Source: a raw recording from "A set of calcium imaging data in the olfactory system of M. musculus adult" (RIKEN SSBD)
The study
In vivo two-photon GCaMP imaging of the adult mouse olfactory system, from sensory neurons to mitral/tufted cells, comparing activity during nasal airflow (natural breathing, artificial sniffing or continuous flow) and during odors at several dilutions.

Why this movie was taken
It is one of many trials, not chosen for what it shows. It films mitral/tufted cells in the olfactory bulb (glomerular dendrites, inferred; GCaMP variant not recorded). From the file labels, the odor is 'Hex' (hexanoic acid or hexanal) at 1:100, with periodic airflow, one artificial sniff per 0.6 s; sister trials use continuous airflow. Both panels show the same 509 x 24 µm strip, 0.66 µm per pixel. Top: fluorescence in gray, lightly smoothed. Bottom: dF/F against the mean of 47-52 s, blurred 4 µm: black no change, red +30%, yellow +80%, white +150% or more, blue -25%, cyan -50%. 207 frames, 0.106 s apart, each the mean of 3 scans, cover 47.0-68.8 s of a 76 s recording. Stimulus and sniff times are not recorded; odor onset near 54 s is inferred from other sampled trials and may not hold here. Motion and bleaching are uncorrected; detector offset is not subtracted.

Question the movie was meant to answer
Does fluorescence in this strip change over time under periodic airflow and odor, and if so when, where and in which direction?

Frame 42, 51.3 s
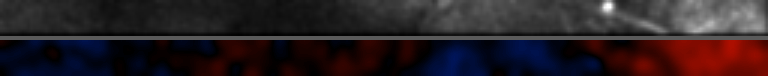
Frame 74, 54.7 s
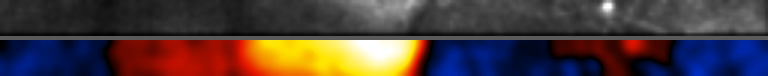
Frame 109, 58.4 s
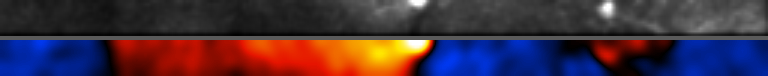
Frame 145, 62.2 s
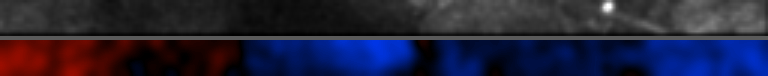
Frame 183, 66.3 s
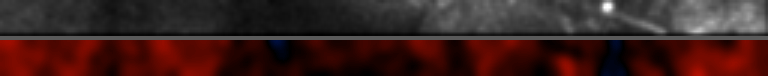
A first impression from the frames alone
The weak territory's volleys grow while its neighbour's shrink. Seen: this territory reaches about +35% at 54.7 s and is below its mean in the sampled frames from 55.0 to 56.3 s. It is then clearly raised at 57.6, 58.4 and 59.4 s and highest at 60.0 s, while the strong neighbour's peaks decline in the kymograph. Inference: this may be relief from lateral inhibition as the strong glomerulus adapts, facilitation, or slow odorant accumulation at lower-affinity receptors. A single concentration change cannot easily explain opposite trends in neighbours given the same stimulus, although saturation or receptor adaptation in the strong one could.

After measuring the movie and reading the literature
Weak glomerulus response grows while neighbour's shrinks
In both of two trials with sniff-like airflow from one imaged spot, a weakly responding patch of the mouse smell centre answered odor pulses about a third to a half more strongly by mid-train while its strongly responding neighbour faded, a kind of change already described for this brain region.

What caused the growth is untested: this dataset offers no interneuron silencing, dilution series or sensory-axon recording of this field. Two results also limit the claim: slow growth is absent in 2 of 2 continuous-airflow movies, and it weakens when the suppressed far-left territory is subtracted.

The strip holds several sharply bordered territories, taken to be glomeruli (inferred). At about 54.5 s two adjacent ones are excited on every 0.6 s cycle while others are mostly suppressed. Does the weaker one grow while the stronger fades?

In the main movie it does. The weak territory fires ten volleys whose peaks rise from +83% to about +110% by the fifth and then stay level, with troughs that show no trend. The reader's 'below mean' frames were troughs. The strong territory rises once, to +289% at volley 2, then falls to about +198%. Frames at matching phase three cycles apart rise too. Simulated constant volleys, averaged three scans per frame as here, give so clear a trend in 0.2% of runs, though averaging biases the first volley comparison by 6%. A detector offset would change percentages, not direction.

Late volleys exceed the first in 4 of 4 movies. Growth beyond volley 2 appears in 2 of 2 periodic movies (1.28x and 1.37x) and in 0 of 2 continuous ones (1.03x and 1.00x), where the weak and strong territories step up together from volley 1 to 2.

That shared step cannot be release from the neighbour's inhibition. In periodic flow, however, slow growth mirrors the neighbour's decline (r about -0.97), and it occurs only where the neighbour's peaks fall by about a quarter rather than a tenth, so disinhibition stays possible (about 25%). After far-left subtraction the growth over volleys 2-10 has p 0.058 in the main movie and 0.77 in movie 27; the subtraction is noisy, and unchanged troughs argue against a purely shared signal, but it leaves doubt. I favour separate dynamics in each territory, facilitation in the weak and adaptation in the strong (about 55%, inference).

The source paper, probably Iwata et al. 2017, could not be opened. The phenomenon is in print: PMC8059884 reports facilitating and adapting glutamate input to mitral/tufted dendrites across inhalations, with matching calcium, hexanoic acid as a facilitating example, and at higher concentration stronger adaptation in strong glomeruli with slowly increasing responses in weak ones. This movie is another example. Only the airflow dependence, 2 trials against 2 in one field, would be new.

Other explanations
1. Relief from lateral inhibition as the strong territory adapts, about 25%.
For: slow growth is seen in 2 of 2 movies where the strong peaks fall about 25% and in 0 of 2 where they fall about 10%. Cycle-mean growth is graded likewise (+0.15, +0.16 with strong -0.65, -0.57; +0.08, +0.10 with -0.32, -0.28). Far-left suppression eases slightly.
Against: the volley 1-2 step in continuous flow with a rising neighbour; the suppressed mid territory barely eases in periodic flow and not at all in continuous flow. Causal test not possible here.
2. Odor concentration building up over the first pulses, with the strong territory adapting or saturating, about 15%.
For: volley 1 to 2 rises in both territories in 4 of 4 movies.
Against: in periodic flow the weak one grows on to volleys 4-5 while the strong one falls from volley 2; receptor adaptation could reconcile this.
3. Artefact (frame phase, 3-scan averaging, drift, scatter, display), about 5%.
Against: simulation, phase-matched frames and replicates. Light spilling from the strong territory would fall. For: the far-left subtraction result and a +6% sampling bias at volley 1.

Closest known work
PMC8059884 (opened, passages read). Same: mitral/tufted dendrites in mouse glomeruli over repeated inhalations. It defines an index (T2-T1)/Tmax for facilitation and adaptation, gives hexanoic acid as an example of a slow 'facilitating' rise, and states that higher concentration leads to stronger adaptation in strongly responsive glomeruli and 'recruitment of slowly-increasing responses in weakly-responsive glomeruli' (its Fig. 5E, per text and caption; figure not seen). The index in calcium matches that in glutamate (r 0.87 and 0.90). Differs: mainly glutamate imaging, and no pulsed odor under continuous airflow in the passages read. Left as new: only the airflow dependence, 2 trials against 2.
Not opened, abstracts only: PMC4585128 (glomerular habituation reflects reduced peripheral input; covers the strong decline); PMC6367436 (strong lateral inhibition onto M/T cells is scarce, mildly against rival 1); PMC4672005 (M/T response time courses change with concentration and adaptation).

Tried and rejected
Frame phase and 3-scan averaging as the cause: a constant train rarely gives the trend (0.2% by rho, 1.3% by ratio), though they bias late/first by +6%. Sampling phase does explain the reader's apparent lack of response at 55.0-56.3 s.
Baseline drift: no trough trend in any movie.
Motion and saturation: rejected for the main movie.
Weak-strong correlation as proof of coupling: rejected, since two opposite monotone trends always correlate.
Whole-train gain fit: significant in periodic movies (p 0.006, 0.004), not in continuous ones (p 0.07, 0.05), and not after volley 1 there (p 0.67, 0.90).
Far-left subtraction as a haze control: weakens the slow growth and is not resolved.

